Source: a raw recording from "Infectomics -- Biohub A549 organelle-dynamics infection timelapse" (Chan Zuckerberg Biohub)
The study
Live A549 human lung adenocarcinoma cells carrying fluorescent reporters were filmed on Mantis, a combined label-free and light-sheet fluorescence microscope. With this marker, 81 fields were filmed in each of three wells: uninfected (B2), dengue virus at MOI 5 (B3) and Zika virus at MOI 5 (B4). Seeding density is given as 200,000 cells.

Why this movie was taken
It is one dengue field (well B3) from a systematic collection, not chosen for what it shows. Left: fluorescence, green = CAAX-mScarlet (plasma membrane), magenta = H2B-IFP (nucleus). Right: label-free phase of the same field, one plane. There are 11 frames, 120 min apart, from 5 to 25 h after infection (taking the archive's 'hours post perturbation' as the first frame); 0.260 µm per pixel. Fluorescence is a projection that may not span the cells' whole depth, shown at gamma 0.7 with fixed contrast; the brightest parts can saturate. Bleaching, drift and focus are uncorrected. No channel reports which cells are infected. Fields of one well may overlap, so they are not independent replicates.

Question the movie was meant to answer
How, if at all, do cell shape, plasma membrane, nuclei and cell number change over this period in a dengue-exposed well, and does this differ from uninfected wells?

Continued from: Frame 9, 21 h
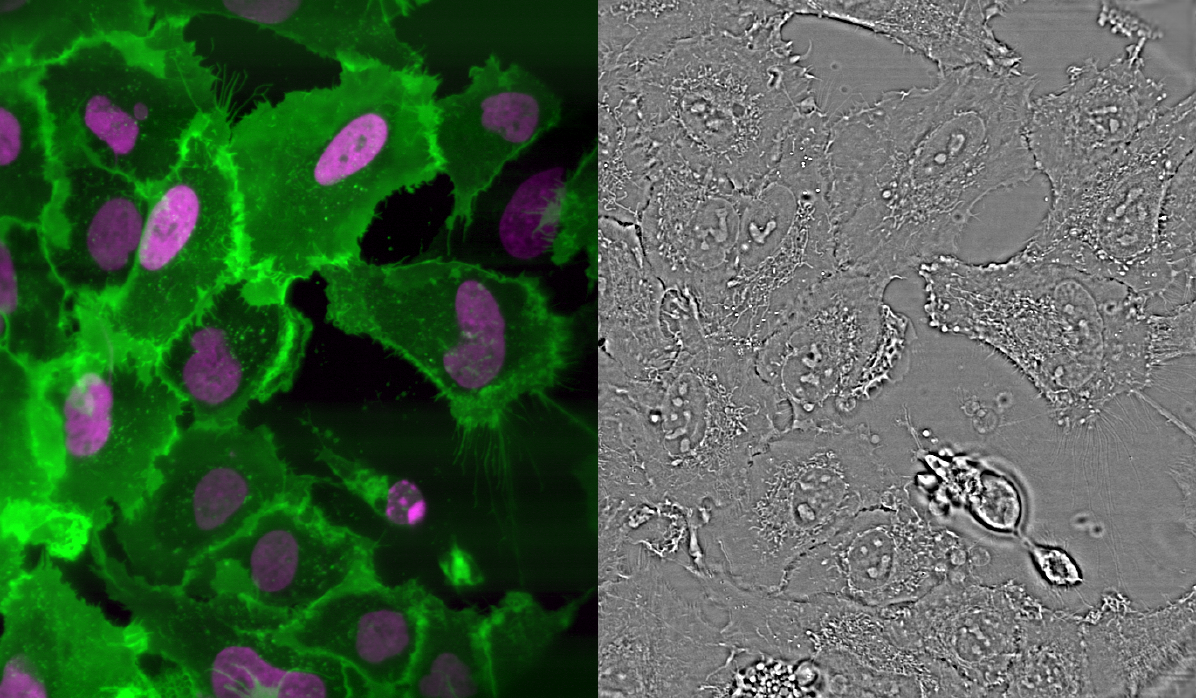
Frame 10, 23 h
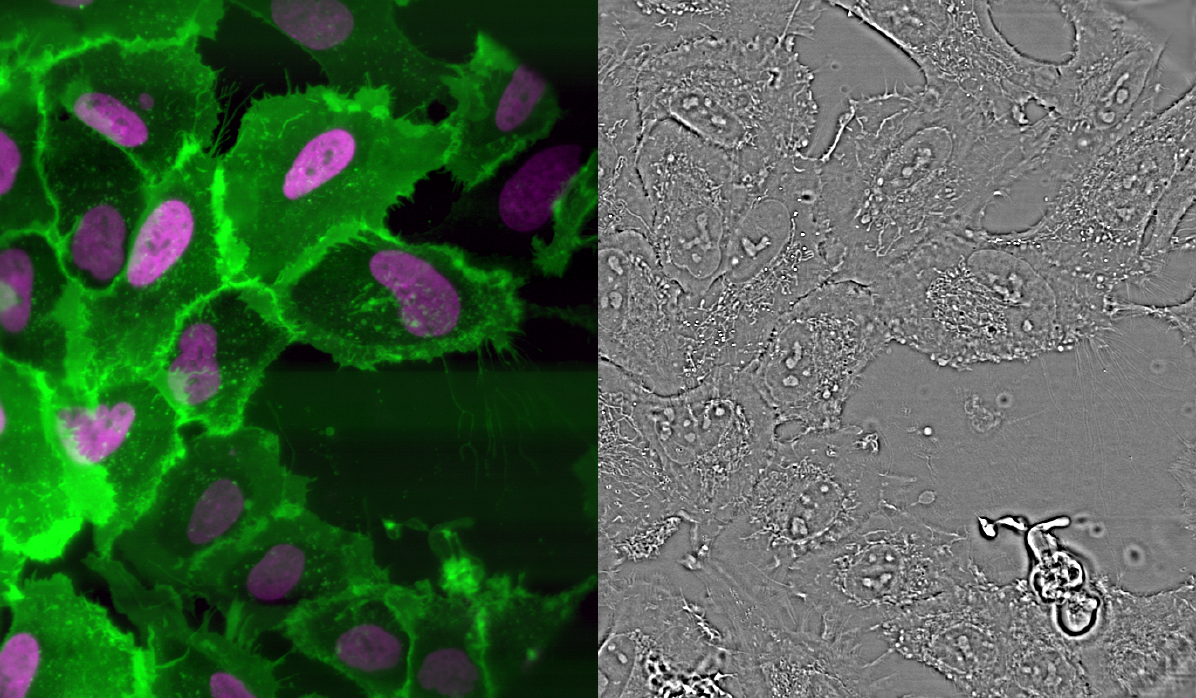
The survivors have tightened against one another instead of filling the dead cell's space. The right-hand neighbour carried its nucleus about 19 µm up and inward, left retraction fibres on the bare surface, and now meets the central and upper cells along CAAX-mScarlet seams, which removes the small gap between them. The central cell has exchanged its ruffle for a broad margin reaching that neighbour. Actin-driven protrusion stabilised by renewed adhesion is the likely mechanism. Phase shows the space still bare, so the faint fluorescence there is background.

The corpse has shifted about 25 µm onto the margin of the lower cells as a refractile vesicle cluster and retains only faint H2B-IFP specks. Late apoptotic breakdown and histone loss would fit, as would drift out of the sampled depth; engulfment is not evident.

The central cell's nucleus stays bilobed. The lower-left nucleus, the former bridge partner of the micronucleated cell, is now deeply notched beneath overlapping membrane, probably deformed by crowding or cytoskeletal force. The micronucleus-like body persists. I see no new mitosis and no new death among the tracked cells, and a bleb cluster remains at the bottom edge. Most of the sheet at 23 h is therefore still spread and intact.

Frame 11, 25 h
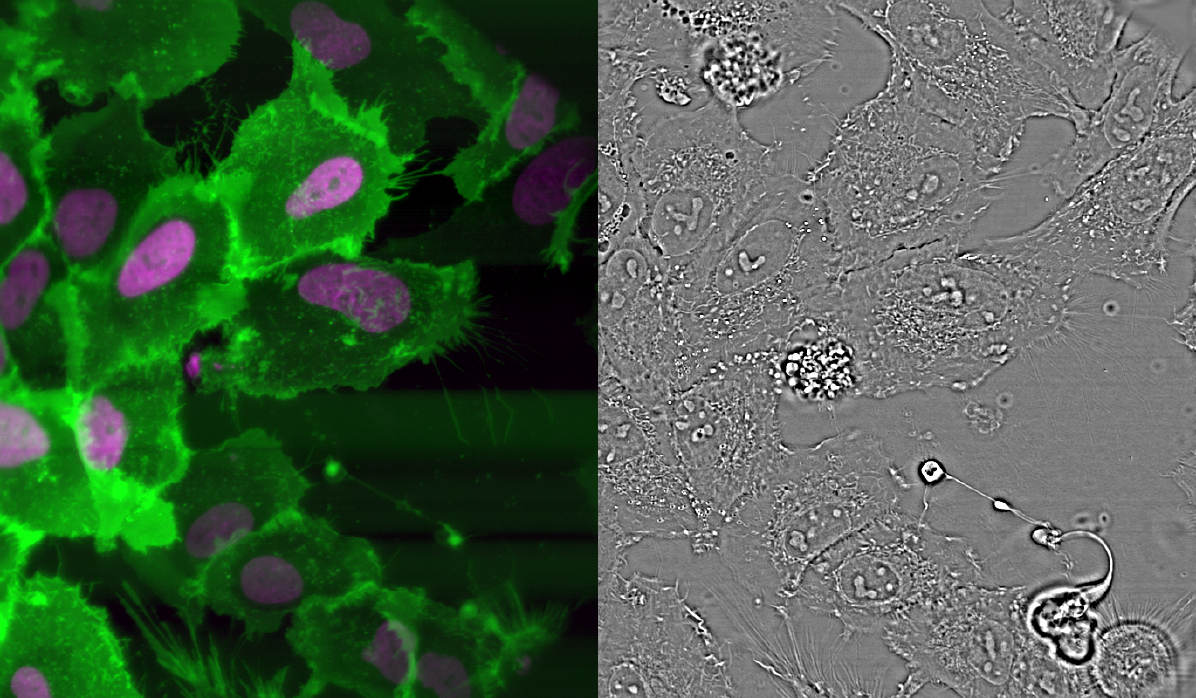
Cell death has now picked up: two more A549 cells have probably died by apoptosis within one interval. The central cell with the bilobed nucleus, a daughter of the 17 h division, is gone. A shrunken cluster of refractile blebs lies beside its former place, and its H2B-IFP has collapsed into a small dense fragment with specks, as caspase-driven contraction and chromatin breakdown would produce. The upper-left cell, one of the sisters once joined by a chromatin bridge, has lost both its nucleus and its micronucleus-like body; a similar granular corpse lies just above, without H2B-IFP, so that link is less certain. Its bridge partner survives, and its nucleus has lost the deep notch, supporting reversible deformation.

The survivors respond quickly. The right-hand neighbour has carried its nucleus about 15 µm inward and spread into part of the vacated area. The first corpse trails beaded CAAX-mScarlet threads. A cell at the bottom right has rounded within a fringe of retraction fibres, with no blebs and a small compact H2B-IFP figure, so it is more probably mitotic than dying.

Dengue could be responsible, but in published A549 infections death became prominent only by 48 h, although virus output peaked by 24 h (PMC3817122). Chromosomal damage or ordinary turnover could also contribute.

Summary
These A549 cells form a loose, motile epithelial sheet. Cells probably advance by actin-driven protrusion, contract and release adhesions behind, then pause or turn at neighbours. CAAX-mScarlet shows this as lamellae, retraction fibres and contact seams; nuclei moved up to about 40 µm in 2 h. Three divisions completed: between 5 and 7 h, between 11 and 13 h (rounded at 11 h), and between 15 and 17 h. The first was faulty. Its daughters stayed joined by an H2B-positive chromatin bridge, one with a micronucleus-like body; the bridge was still continuous at 17 h and had probably broken by 19 h. By 21 h the large lower cell had died, probably by apoptosis, leaving a blebbed corpse with collapsed chromatin and bare substrate. Survivors tightened together at 23 h rather than covering that space. By 25 h two more cells had probably died, one less certainly, and a probably mitotic cell had rounded at the bottom right. Most survivors remained spread, with nucleoli.

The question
Partly. Most cells kept their shape, membrane, nuclei and motility through 19 h and kept dividing; probable deaths appeared at 21 and 25 h, and a cropped bleb cluster at the bottom edge from 21 h may be another. Nuclear outlines varied in both directions, with no shared trend. Visible nuclei rose from about 13 to about 16, but cells crossed the edges, so this is not net growth. The sheet had nearly closed by 19 h, then reopened around the dead cells. In three uninfected fields from the same archive, nuclei rose further (roughly 9–16 to 22–27), the sheet closed and stayed closed, and I saw no comparable group of blebbed corpses at 21–25 h; two other dengue fields did contain them at 25 h. This suggests more late death and less growth with dengue. It remains weak: few fields, one well each, unequal starting densities, no infection marker.

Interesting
A chromatin bridge lasted at least 10 h in migrating cells, close to the median of about 10 h reported in other human cells, where actomyosin force is needed to break it (PMC7347108). I am confident of the bridge, less of the moment it broke. Image every few minutes with a bridge-envelope marker and inhibit myosin.

Abnormal nuclei may mark cells prone to die. The central cell's nucleus was lobed from 21 h, and the micronucleated bridge daughter was probably dead by 25 h. But the other bridge daughter survived, and the first cell to die had a smooth nucleus at 19 h. Chromosomal instability, early apoptosis or infection could explain it; confidence is low. Track nuclei blind to treatment in all wells, then stain for dengue antigen and cleaved caspase-3.

The first corpse, connected to a fragment by a thread at 21 h, trailed beaded CAAX-mScarlet threads by 25 h. Stretched retraction fibres are the simpler reading, because beaded apoptopodia were described in monocytes and not found in the epithelial lines tested (PMC4490561). Use minute-scale imaging with annexin V.

A cell crossed the gap and met the central pair at 13 h, turned aside by 15 h and doubled back by 17 h. This could be contact inhibition of locomotion or chance. Track collisions every few minutes, comparing turns with and without contact, and perturb E-cadherin.

